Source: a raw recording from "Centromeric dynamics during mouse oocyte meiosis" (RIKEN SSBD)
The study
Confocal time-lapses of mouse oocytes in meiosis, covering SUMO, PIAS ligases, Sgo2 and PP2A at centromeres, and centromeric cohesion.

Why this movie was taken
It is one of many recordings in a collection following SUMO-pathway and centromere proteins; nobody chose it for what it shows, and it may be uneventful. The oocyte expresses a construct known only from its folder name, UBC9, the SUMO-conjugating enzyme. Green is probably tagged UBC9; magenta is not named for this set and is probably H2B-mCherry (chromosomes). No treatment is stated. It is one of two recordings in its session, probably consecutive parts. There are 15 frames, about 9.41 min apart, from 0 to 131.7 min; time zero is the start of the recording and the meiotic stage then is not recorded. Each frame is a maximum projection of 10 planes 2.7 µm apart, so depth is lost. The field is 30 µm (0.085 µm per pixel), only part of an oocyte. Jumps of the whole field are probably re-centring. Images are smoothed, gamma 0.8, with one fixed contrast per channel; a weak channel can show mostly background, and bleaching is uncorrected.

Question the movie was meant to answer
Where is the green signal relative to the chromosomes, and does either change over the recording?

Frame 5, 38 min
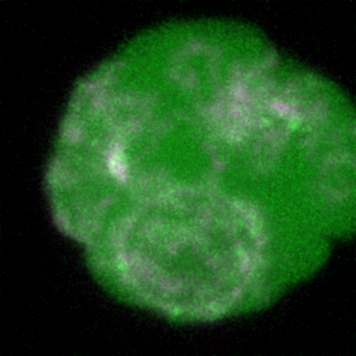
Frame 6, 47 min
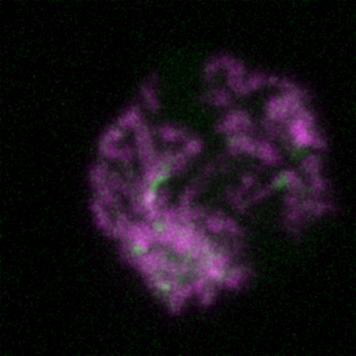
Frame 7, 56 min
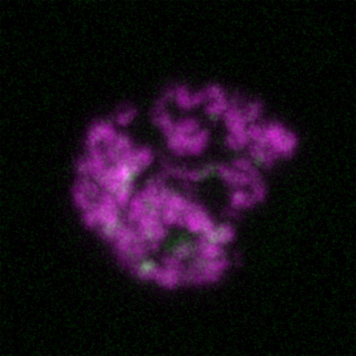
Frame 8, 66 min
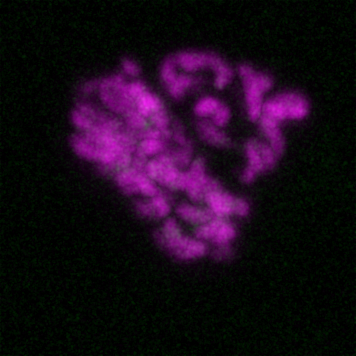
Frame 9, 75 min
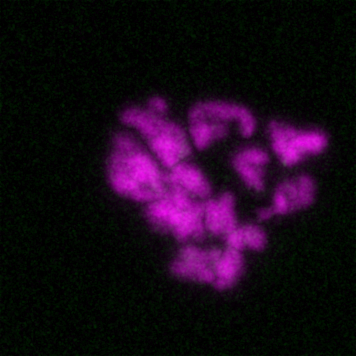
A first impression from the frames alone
A curved UBC9 structure, partly free of DNA signal, outlives envelope breakdown. Seen: after free UBC9 has gone (47 min), a bent streak about 3 µm long lies beside a bright chromatin spot, and much of its length has little H2B. At 56 min it is no longer separate, but a bright UBC9 focus lies on the neighbouring chromatin; by 66 min both are lost. Inference: it may be a fragment of perinucleolar shell, a SUMO-rich body leaving a chromocentre, or stretched pericentromeric material. A short bright arc on the nucleolar rim at 0-9 min has a similar shape, so the streak may be a surviving rim piece, but continuity was not followed. Motion between channel exposures is less likely because nearby strands register well.

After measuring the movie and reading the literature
UBC9 streak probably left from a pre-breakdown heterochromatin clump
In one of two mouse egg cells filmed as the nucleus opened, the tagged SUMO-attaching enzyme briefly remained as a short bent streak, most likely what was left of a deposit already on a dense DNA clump; the other cell kept a similar deposit, but as a compact spot.

What could not be tested comes first: single planes, motion within the 9-minute gap, and marker identity. The streak itself was seen in one frame of one of two UBC9 oocytes filmed through breakdown.

Before breakdown, probable tagged UBC9 fills the nucleus and is concentrated on H2B-bright chromocentres and around the nucleolus. Between 38 and 47 min most soluble signal leaves (median green in the nuclear area 105 to 21), exposing what stays bound. The streak is part of that residue: 3.3 by 0.9 µm, unsaturated and far above background. Its lower half lies on the brightest chromatin. Its upper 1.4 µm keeps its UBC9 while H2B falls to about 40% of that level, so it is DNA-poor rather than DNA-free. By 56 min a focus lies on chromatin; by 66 min little remains.

The best origin is the left chromocentre. It holds the brightest deposit on that side, enough to supply the streak, and its position relative to a nucleolar-edge focus contracts as collapsing chromatin would. This identity is inferred. The nucleolar-rim arc fades well before breakdown.

In L29, a chromocentre deposit also outlasts the soluble pool, for two frames, without a streak. Retention is selective: a strong focus remains on 1 of 2 UBC9-bright chromocentres in the main movie and 1 of the 3 H2B-brightest in L29; the main movie's right chromocentre loses most of its excess by 38 min. Two DNA-free bodies in L29 were not recovered after breakdown, though tracking is coarse. Against a pure chromocentre account, a small DNA-poor UBC9 spot sits beside the right chromocentre at 38 min, and a SUMO2 body in L23 survives for at least six frames. A separate SUMO body therefore remains possible.

Could imaging have made the DNA-poor half? Local channel shifts at 47 min are no larger than in intact nuclei, and no rigid shift tested places both halves on bright H2B. A 0.3 µm local shift does improve the match. Non-rigid motion, or overlap from planes 2.7 µm apart in a maximum projection, could still have produced it; the existence of the UBC9 residue could not come from that.

SUMO on pericentromeric heterochromatin and the nucleolar rim of mouse oocytes is already reported (PMC9194678), and chromocentres are known to be mobile (PMC10716162). The source paper could not be opened, and its Figure S1C may show this. What remains is brief, selective retention of UBC9 and one suggestive shape, whose mechanism is untested.

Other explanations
1. Separation from DNA produced mainly by motion between channels or by projection: about 30%, compatible with the chromocentre origin. For: aligning the neighbourhood by 0.3 µm raises correlation (0.60 to 0.72; 0.70 to 0.78); planes are 2.7 µm apart and exposure order is unknown. Against: local shifts at 47 min (median 0.19, max 0.54 µm, 33 blocks) are no larger than in intact-nucleus frames (medians 0.09-0.19, max 0.43-0.95), and no rigid shift tested puts both halves on bright H2B. Non-rigid motion and depth overlap are not excluded.
2. A separate UBC9/SUMO nuclear body beside or leaving a chromocentre: 17%. For: DNA-free UBC9 bodies in L29; SUMO2 body in L23 persisting over at least six frames; in the main movie at 38 min a small DNA-poor UBC9 spot lies beside the right chromocentre (x294,y124; H2B 57 against 52 around it), with excess about 10.6 thousand, and a spot of 10.1 thousand is on that side at 47 min. That counts against my first statement that the main movie has none. Against: it is across the nucleus and has a third of the streak's signal; L29's free bodies were not recovered.
3. Perinucleolar shell fragment: 9%. For: other residual foci lie on the nucleolar edge. Against: the arc is bright at 9 min, weak by 19-38 min, and the streak's position fits the chromocentre better.
4. New recruitment at breakdown: 3%; no rise in excess.
5. Noise or saturation: under 2%.

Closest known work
Nearest opened: PMC9194678 (passages). Same: in fixed mouse oocytes SUMO lies on pericentromeric heterochromatin and the nucleolar heterochromatin rim; UBC9 can occupy speckles apart from heterochromatin (crediting Ihara et al. 2008). Differs: no live UBC9 through breakdown. What is left as new: the brief retention of UBC9 on some chromocentres after soluble UBC9 leaves, and one streak.
PMC10716162 (passages): live satellite DNA and H2B; H2B-bright mobile chromocentres through breakdown; distension after irradiation or ageing. Differs: no SUMO/UBC9.
PMC4016838 (passages): DNA-dye time-lapse through breakdown; condensation, chromocentre movement, later threads. Differs: no UBC9.
PMC5222697 (abstract only): SUMO-dependent non-DNA ring complex in C. elegans oocytes; different species and geometry.
Ihara et al. 2008: not found open, not opened.

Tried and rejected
Whole-frame channel offset: (1,1) px, insufficient. Excess motion at 47 min: my first reading of local misregistration is withdrawn, because intact-nucleus frames show similar local shifts. 'No free body in the main movie': withdrawn, a small one is present at 38 min. General retention on chromocentres: rejected, only 1 of 2 and 1 of 3 keep a strong focus. Free-body tracking in L29 used one global shift; the frame-3 list of green maxima shows no DNA-poor peak as strong as before, but small DNA-poor foci (excess 37-42) remain on the nucleolus, so one of the two bodies could have shrunk or moved. A first shift-map script returned no output and was redone. Integrated excess uses gamma-corrected, maximum-projected display values and is approximate. Diffuse UBC9 lowers sensitivity for DNA-poor bodies before breakdown.

